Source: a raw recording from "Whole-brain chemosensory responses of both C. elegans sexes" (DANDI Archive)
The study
Adult C. elegans hermaphrodites and males (NeuroPAL strain with GCaMP6s in all neuronal nuclei) are held in a U-shaped microfluidic trap. Food, pheromone, odour, salt, osmotic and toxic cues flow past the nose in random order, each for 15 s followed by 45 s of buffer, to compare chemosensory responses across the brain between the sexes.

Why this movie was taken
It is one recording of many, not chosen for what it shows. An adult hermaphrodite gets isoamyl alcohol 1:1,000,000 (weak odour) from 15.0 to 30.1 s, its first presentation in the recording, with buffer before and after. Left panel: whole field, head on the right (nose up), tail on the left, mid-body out of view; green is GCaMP6s (brighter means more calcium), magenta a calcium-insensitive red nuclear marker. Small specks along the body can be gut autofluorescence. Right panel: the head enlarged 2x, GCaMP6s alone in gray. Spinning-disk volumes, maximum projection of 23 planes, so nuclei at different depths can overlap. 160 frames, 0 to 59.77 s, about 0.38 s apart; 0.4 µm per pixel (left panel). Fixed contrast; motion and bleaching not corrected. Neurons are not identified by name.

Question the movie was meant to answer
Does GCaMP6s signal in any head or tail nuclei change during or after the odour, and if so where and when?

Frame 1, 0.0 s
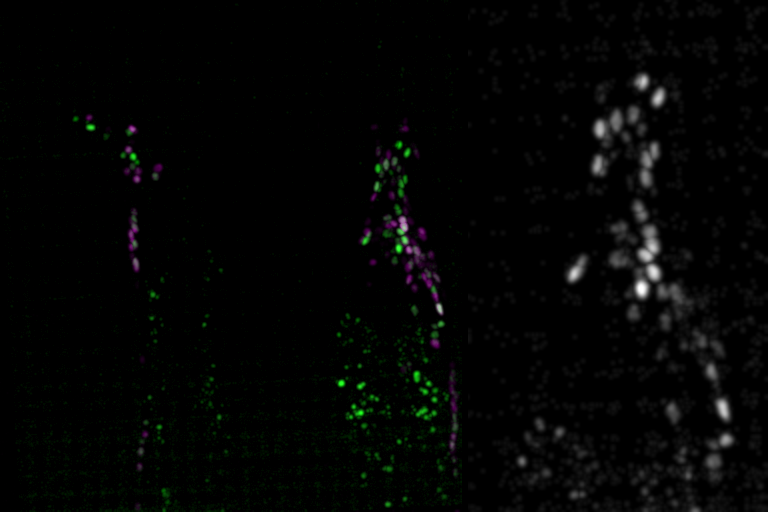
The hermaphrodite's nervous system has 302 neurons, most of them packed into head ganglia around the nerve ring, with smaller ganglia in the tail and motor neurons along the ventral cord. In the head, the nuclei form an anterior group behind the nose, a dense middle group and a trail running back along one side, probably into the ventral cord. The tail has its own clusters and a row of nuclei, and the scattered GCaMP6s-channel specks behind the head, with no red marker, are probably gut autofluorescence.

Amphid sensory cilia open at the nose and pass signals through interneurons to motor neurons. In other work, attractive isoamyl alcohol acts mainly through AWC, which is tonically active: odour lowers its calcium, and removal produces a rebound. AWA can respond at onset. The coming dilute pulse therefore tests for both ON and OFF responses.

The worm is now in buffer, 15 s before odour. GCaMP6s is already uneven: several middle-group nuclei and one set apart beside them are bright, while many marker-positive nuclei are dim. This may reflect resting calcium, reporter expression or overlapping depths, so one frame cannot show which neurons are active; it supplies the baseline.

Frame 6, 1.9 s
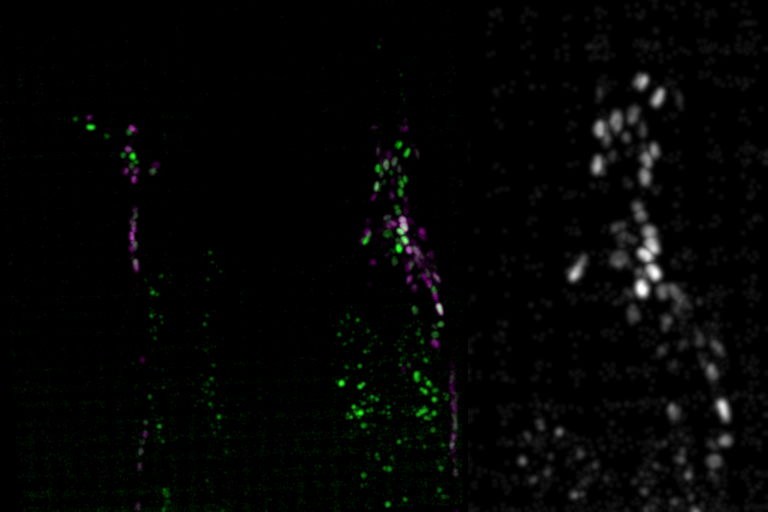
The worm's nervous system is already changing in buffer rather than holding steady. Over these two seconds the nuclear row near the tail begins to gain signal, most clearly its third nucleus from the tail end, and the bright nucleus in the trail toward the ventral cord brightens by about a sixth. The nose-side nuclei of the bright middle row also gain a little, while the bright pair set apart beside them, the front of the anterior group and most tail ganglion nuclei keep their levels.

Two seconds is short, and each gain is only a few times the volume-to-volume flicker, so this could be the start of a shared change or an adjustment at the beginning of the clip. If it is shared, motor-circuit neurons are the likely source, because in other work immobilized worms keep cycling through motor-command states (PMC6624016). GCaMP6s in the nucleus follows slowly, since calcium must spread in from the cytoplasm, so a rise seen now would reflect activity that began somewhat earlier.

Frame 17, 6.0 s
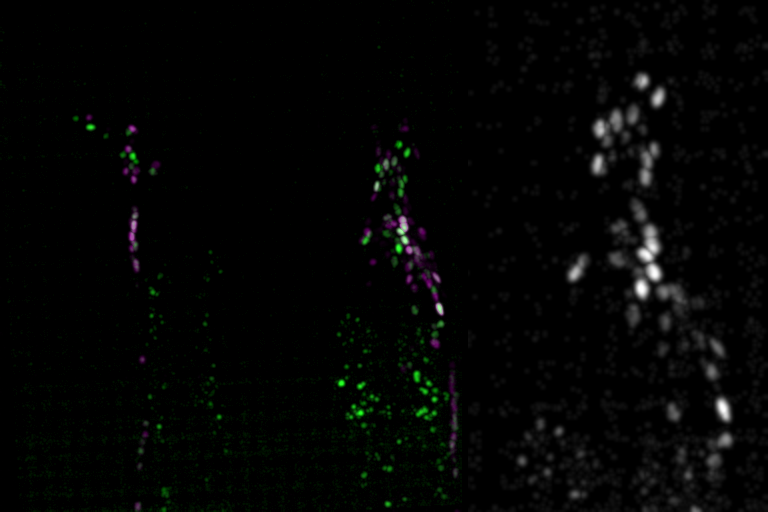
The worm's motor network moves into a new activity state while still in buffer. The two nuclei at the tail end of the row near the tail about double their GCaMP6s signal between roughly 4 and 6 s, cord nuclei farther toward the mid-body rise with them, and in the head the bright trail nucleus gains about a quarter, a slender trail nucleus ahead of it gains more than half, and one nucleus at the back of the anterior group starts to climb. The pair beside the middle group stays level.

A body or depth shift explains this poorly: the worm stays within half a micrometre, immediate neighbours in the row and the tail ganglion hold flat, and a few other nuclei fade instead. The red-marker channel changes in the same nuclei, so it is not behaving as a calcium-insensitive reference here. Opposed groups changing together from head to tail resemble the forward and reverse command states that immobilized worms cycle through in other work (PMC6624016). With odour still 9 s away, the change is spontaneous.

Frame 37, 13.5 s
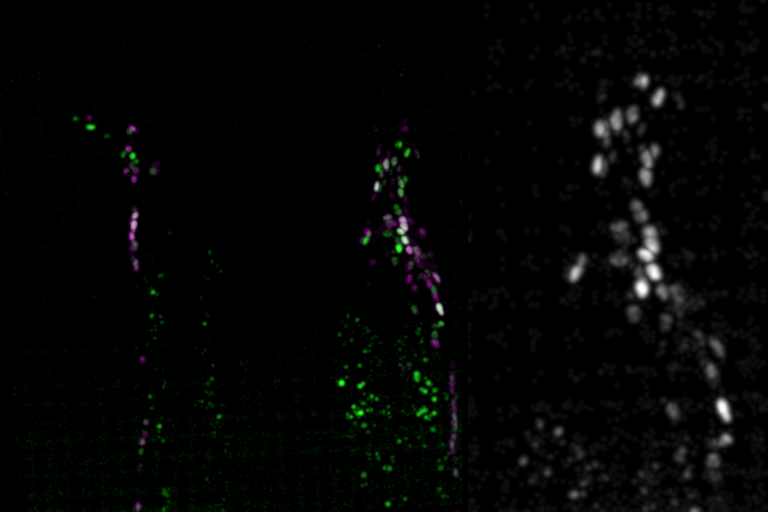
The worm's motor network completes its spontaneous rise and settles on a plateau before the odour arrives. The two nuclei at the tail end of the row near the tail climb further, to about four times their level at 2 s, and a cord nucleus farther toward the mid-body switches on at about 8 s. In the head, a nucleus at the back of the anterior group gains about a fifth, while the bright middle trio and the bright trail nucleus stay high. A small opposed set, best seen in the red-marker channel, keeps fading.

One dim body beside the middle group also drifts up by about a third. That slow ramp matters because it begins in buffer, so a further rise after 15 s could be the same ramp continuing.

In other work, neurons linked to forward and backward commands are anticorrelated and hold their states for long periods (PMC13661047). The worm is probably in one such state now, though without cell identities its direction is unknown. The odour will therefore reach an already active network.

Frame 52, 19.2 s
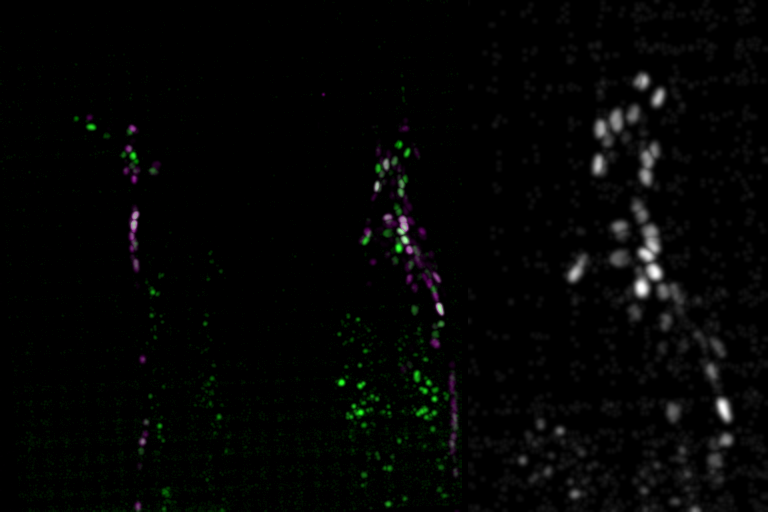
About 4 s into its first dilute isoamyl alcohol pulse, the worm stays in the command-like state it entered in buffer, and one small site beside the bright middle group becomes an ON candidate. The nose-side dim body there gains about 60% over this interval; it had been creeping up since about 8 s, but its climb steepens roughly fourfold near 15.4 s, just after odour onset. A depth shift is unlikely, since its own position and the dim nucleus next to it are stable.

The timing fits an odour-activated neuron such as AWA or a cell downstream of it, but the ramp began before odour. A cord nucleus well away from the nose also brightens at about the same time and the third nucleus of the row near the tail starts to fade, so motor-network drift is an equally good explanation.

The trio, the pair, the bright trail nucleus and the anterior group hold their levels, and the dim nucleus behind the trio does not show a lasting fade. No sustained drop of the kind expected in AWC is evident.

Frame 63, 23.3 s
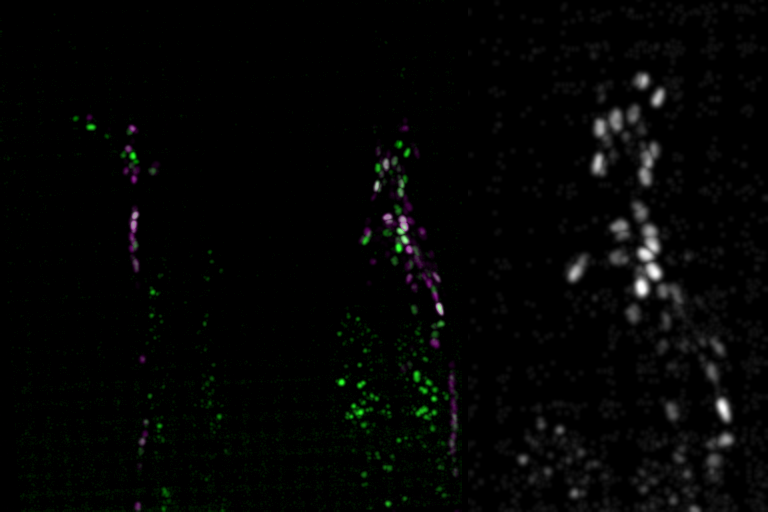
About 8 s into the odour, the dim bodies beside the middle group are still brightening while most of the worm's head neurons hold their state. The nose-side body gains about another quarter and its fainter partner now rises too. This is a sustained climb, not flicker, so the ON candidate strengthens, although a ramp within the ongoing motor state remains possible. The dim nucleus nearer the tail stays level and gives no support to a wider response.

The row near the tail meanwhile starts to come down: its two end nuclei lose about a fifth of their signal and the third, already fading, falls by nearly half. The slender nucleus in the head trail dims as well. Motor-circuit neurons are thus probably beginning to leave their high state one by one.

The bright trio, the pair, the bright trail nucleus and the anterior group are little changed. In other work, AWA depolarizes and AWC is inhibited by isoamyl alcohol, so a rising cell would fit AWA or an interneuron better than AWC, but no cell here is identified.

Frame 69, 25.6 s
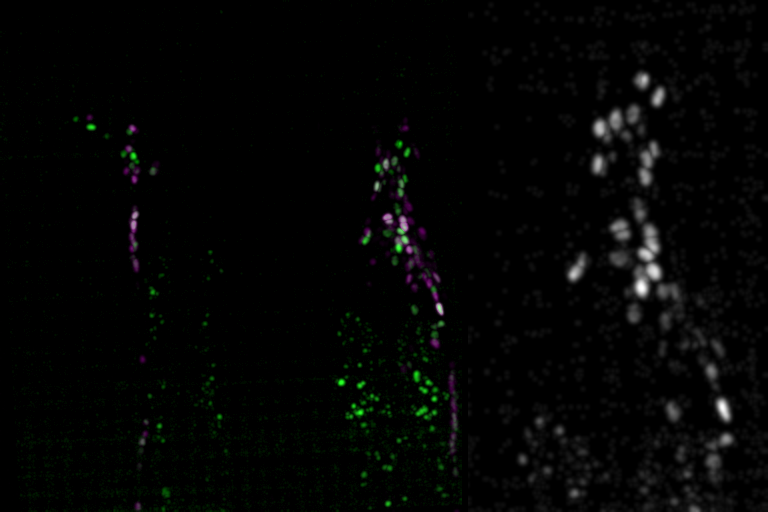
The candidate site beside the middle group reaches its peak just as the worm's motor network begins to switch state, 9 to 10 s into the odour. Both touching bodies there have brightened, to roughly two and a half times their level at 10 s, which is why they now separate as two nuclei. That is a real signal change rather than a single cell seen at a new depth, and it peaks at about 25 s with odour still present.

At about 24 s other neurons start to move together. The nucleus at the back of the anterior group and one of the bright middle trio each lose about an eighth of their signal, the nucleus beside the trio on the trail side loses about a fifth, and a previously dim nucleus tucked between the trio cells starts to brighten.

Some cells falling while others rise is what a command-state transition looks like. Odour could have helped to trigger it, but a similar change happened earlier in buffer, and a delay of nearly 10 s is long for a direct sensory effect.

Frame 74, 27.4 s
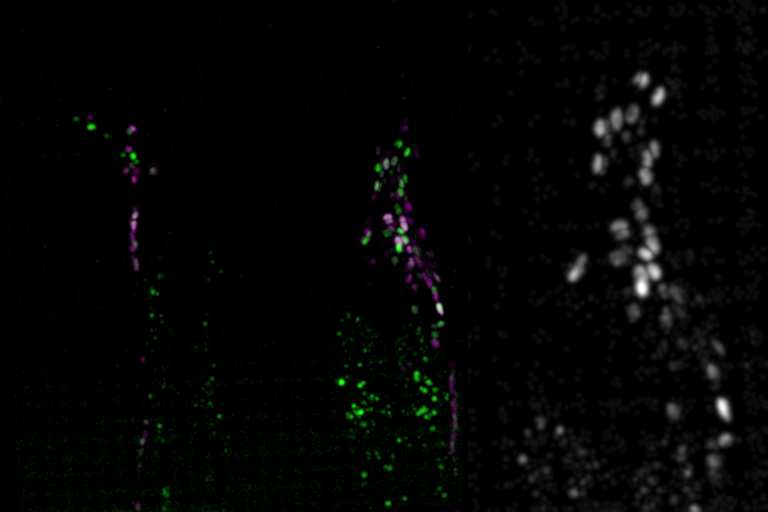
The worm's motor network is now switching state, about 11 to 12 s into the odour. One nucleus tucked between the bright middle trio cells reaches a sharp peak, about three times its earlier level, having begun to rise only about 3 s before. The nose-side nuclei of the middle row and the nucleus at the back of the anterior group each lose about an eighth, the bright trail nucleus starts to dim, and the row near the tail keeps falling. The two bodies beside the middle group turn down from their peak.

A brief burst in one cell as many others decline could mark the transition itself; in other work, turn and reversal commands follow one another in stereotyped sequences (PMC6624016). The brightest trio cell and the pair hold their levels, so this is not a dimming of the whole field.

Since the odour has been constant for many seconds, the timing favours internal network dynamics, possibly influenced by odour. The bodies' decline before removal could be desensitization of an ON response or the end of a state-linked ramp.

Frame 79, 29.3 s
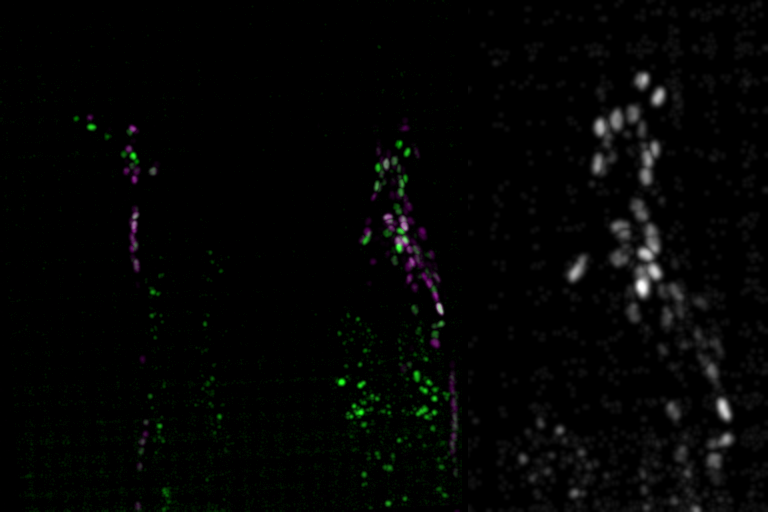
The worm approaches odour removal in the middle of a motor-network transition. The nose-side nuclei of the bright middle row lose about a fifth more signal in these two seconds, as does the trail-side nucleus beside the trio, and the bright trail nucleus and the row near the tail continue down. The nucleus between the trio cells is already fading from its peak, and the two bodies beside the middle group have lost more than a third of theirs.

Other cells move the opposite way: a cord nucleus toward the mid-body and one beside the tail ganglion are rising, so one set is replacing another rather than everything bleaching. The pair and the brightest trio cell remain level.

All these changes began several seconds before 30.1 s, which matters for the next step. A nucleus still rising or falling after removal may only be continuing this transition, so a true AWC rebound would have to appear as a new rise starting after the odour leaves.

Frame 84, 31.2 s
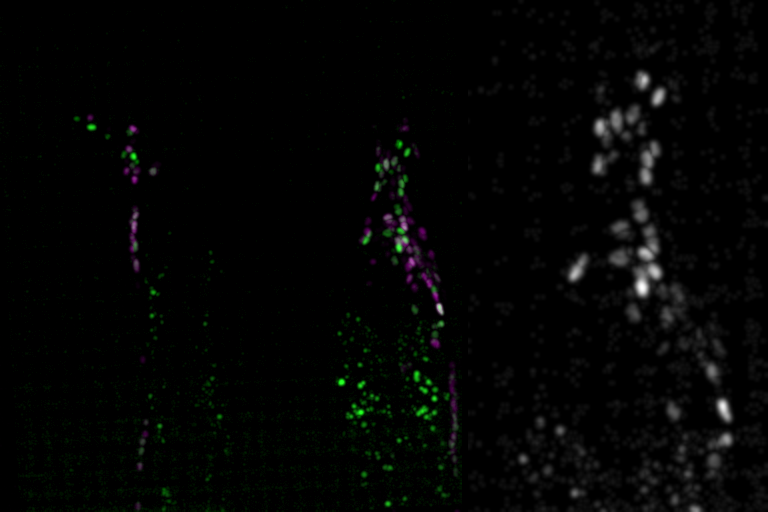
The worm returns to buffer while its motor network is still changing state, and about 1 s after odour removal no separate OFF rebound has started. The nose-side nuclei of the middle row, the bright trail nucleus, the trail-side nucleus beside the trio and the row near the tail all keep falling without a clear break at 30.1 s. The two bodies beside the middle group also continue the decline they began at about 25 s.

A cord nucleus toward the mid-body gains signal quickly now, but it was already rising before removal and lies far from the nose, so it is better read as part of the opposed motor set than as a disinhibited AWC. The brightest trio cell and the pair stay level.

One second is too early to exclude a rebound: in other work, AWC's current after isoamyl alcohol removal has a latency of about 1.25 s (PMC8600271), and nuclear GCaMP6s must then catch up. The ongoing transition will also make a small rebound harder to recognize.

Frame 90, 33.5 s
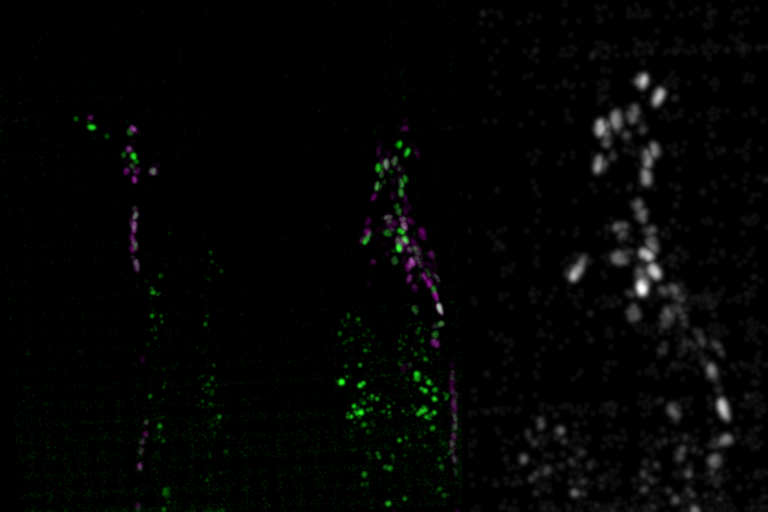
More than 3 s into buffer, the worm's motor network is nearing the opposite state and no new OFF rebound stands out. The nose-side nuclei of the bright middle row lose another fifth and are now at less than half their level before the odour, the bright trail nucleus keeps dimming, and the trail-side nucleus beside the trio is almost as faint as its surroundings. The two bodies beside the middle group are back to their resting level.

The opposed set keeps rising: the cord nucleus toward the mid-body and the one beside the tail ganglion are both clearly brighter. Their rise began several seconds before odour removal, so it cannot be called an OFF response, though removal may have added to it.

In other work, AWC is inhibited by isoamyl alcohol even at 0.9 µM and AWA is activated in a graded way (PMC6894930). A flat AWC is therefore not the obvious expectation; its nucleus may simply be dim, overlapped or masked by the larger motor-network change.

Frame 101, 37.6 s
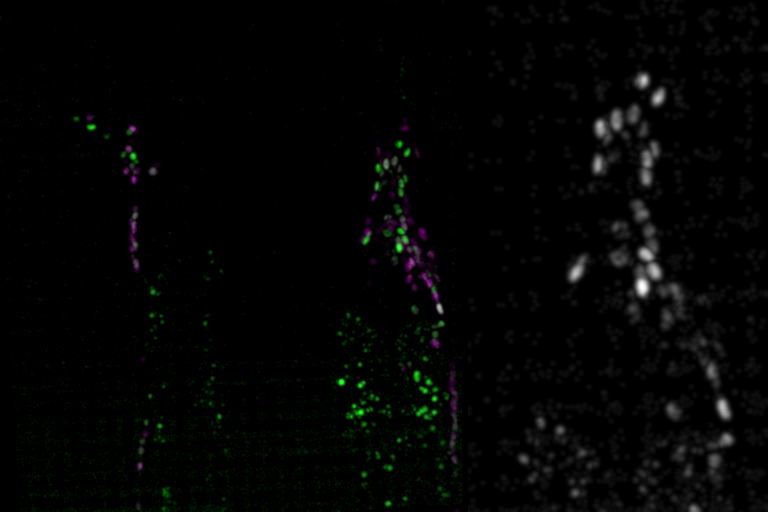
The worm's motor network has settled into the opposite state by about 7 s after odour removal. The nose-side nuclei of the bright middle row fall to less than a third of their level before the odour, the bright trail nucleus drops to about 60%, and the row near the tail is low. The nucleus that burst between the trio cells has returned nearly to rest. The cord nucleus toward the mid-body and the one beside the tail ganglion stay high, completing the exchange between the two sets.

The bright pair and the brightest trio cell remain nearly level, and the dim nucleus behind the trio shows only flicker, so bleaching does not explain the losses.

No nucleus shows a fresh rise that begins with odour removal and cannot be assigned to this exchange. Seven seconds should be enough for a sizeable AWC rebound to enter the nucleus, so either AWC's nucleus is too faint or overlapped to follow, or its response was small in this worm. The network change itself is large, and its cause is unsettled.

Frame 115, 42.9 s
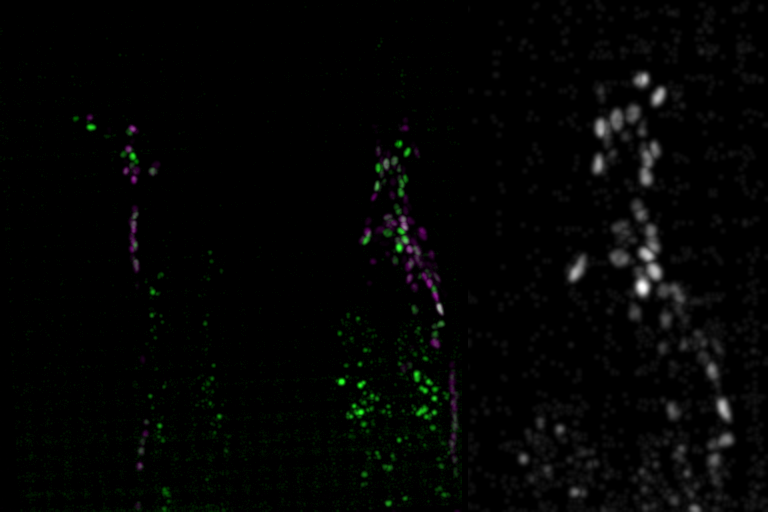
The worm's motor network bottoms out at about 40 s and begins to switch back, 10 to 13 s after odour removal. The nose-side nuclei of the bright middle row reach their lowest level and then start to rise over the last two seconds, so that their signal is already well above the minimum by 42.9 s. The nucleus beside the trio on the trail side about doubles.

The opposed cells turn down at the same time: the nucleus beside the tail ganglion and one behind the middle group are fading, most clearly in the red-marker channel. The row near the tail is still low, so the head leads this reversal. The pair and the brightest trio cell hold steady.

Opposite changes in neighbouring, stationary nuclei fit another command-state transition better than a change of depth. The delay from odour removal is long for an AWC rebound, and a comparable rise took place before any odour, so a spontaneous cycle is the more likely cause.

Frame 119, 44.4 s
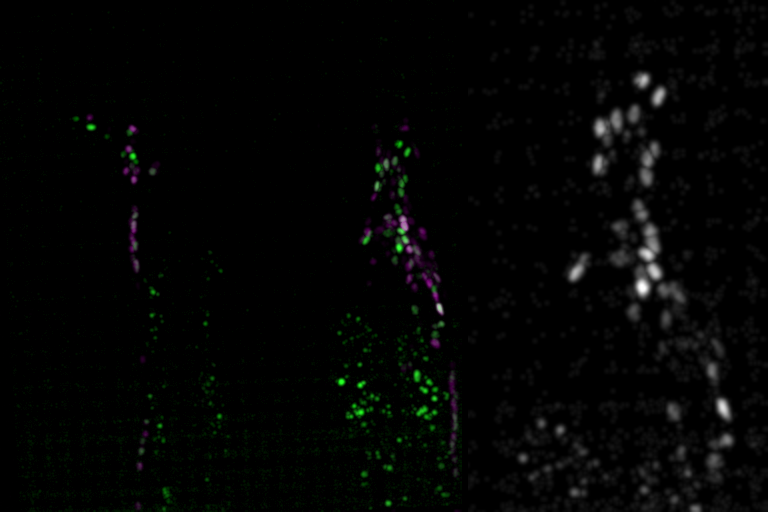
The worm's motor network is switching back quickly, just over 14 s after odour removal. The two nose-side nuclei of the bright middle row gain about 40 to 65% in a second and a half, and the bright trail nucleus recovers by about a seventh. A cord nucleus in the opposed set loses nearly half its signal, so the exchange runs in both directions at once.

The row near the tail has hardly moved, with only its third nucleus starting to lift. The head therefore recovers before the posterior cord, which could reflect the order in which command interneurons and motor neurons are recruited.

The red-marker channel changes with these nuclei, as it did in the earlier transitions, while unchanged neighbours argue against motion. The pair and the brightest trio cell stay level, and the dim nucleus between the middle group and the pair shows only flicker. The rise is shared by motor-network cells rather than restricted to a sensory candidate, so it does not look like an OFF response to odour removal.

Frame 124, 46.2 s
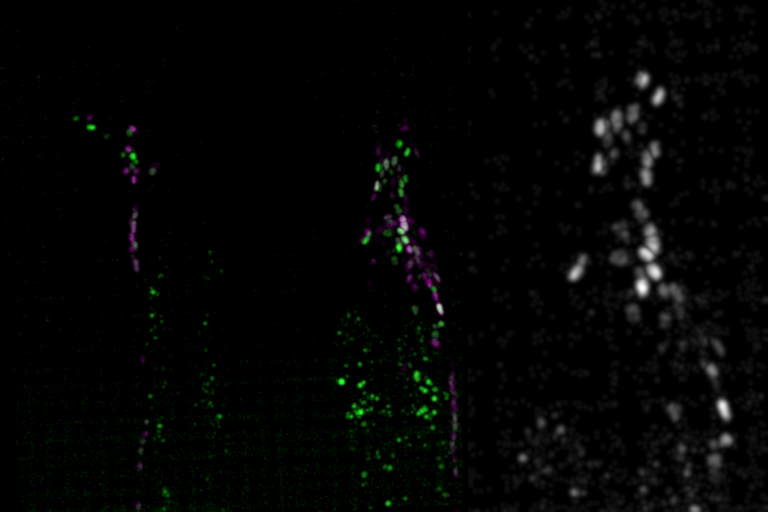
About 16 s after odour removal, the return to the earlier motor state spreads through the worm's head. The bright middle row keeps rising by a further fifth or more, two of the bright trio gain about a tenth, and the nucleus at the back of the anterior group and the bright trail nucleus recover by about an eighth to a fifth. The trail-side nucleus beside the trio and the slender nucleus in the trail rise with them.

In the row near the tail, only the third nucleus is clearly climbing; its two end neighbours are still low. Nuclei of one functional group thus change in sequence, over several seconds, instead of at one instant. The opposed cord nucleus continues to fade.

This many cells moving together indicates a shared network drive. The rise started more than 10 s after odour removal and matches the set that rose before the odour, so it is best attributed to the worm's own state cycle, with a delayed odour effect not excluded by a single trial.

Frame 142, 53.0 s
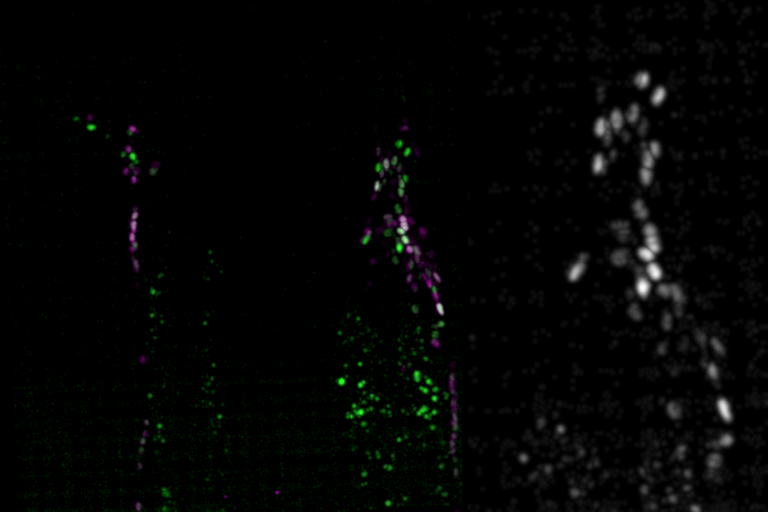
The worm's head neurons settle back on their high plateau, and the posterior cord now joins them. The middle row, the back of the anterior group and the bright trail nucleus stay near the levels regained by about 47 s, still a little below those before the odour. In the row near the tail, the third nucleus rises to nearly its early level and the two end nuclei begin to climb from about 49 s, one of them with a brief dip. Posterior motor neurons therefore follow the head by several seconds, as calcium builds up in each cell at its own pace.

The red-marker channel again rises in the same row, but adjacent nuclei stay flat in both channels, so motor-neuron activity explains the change better than a body or depth shift. The opposed cord nucleus is low again.

The two bodies that brightened during the odour remain at rest, although the network is back in its high state. No AWC-like rebound is seen, but a dim or overlapped nucleus could hide one.

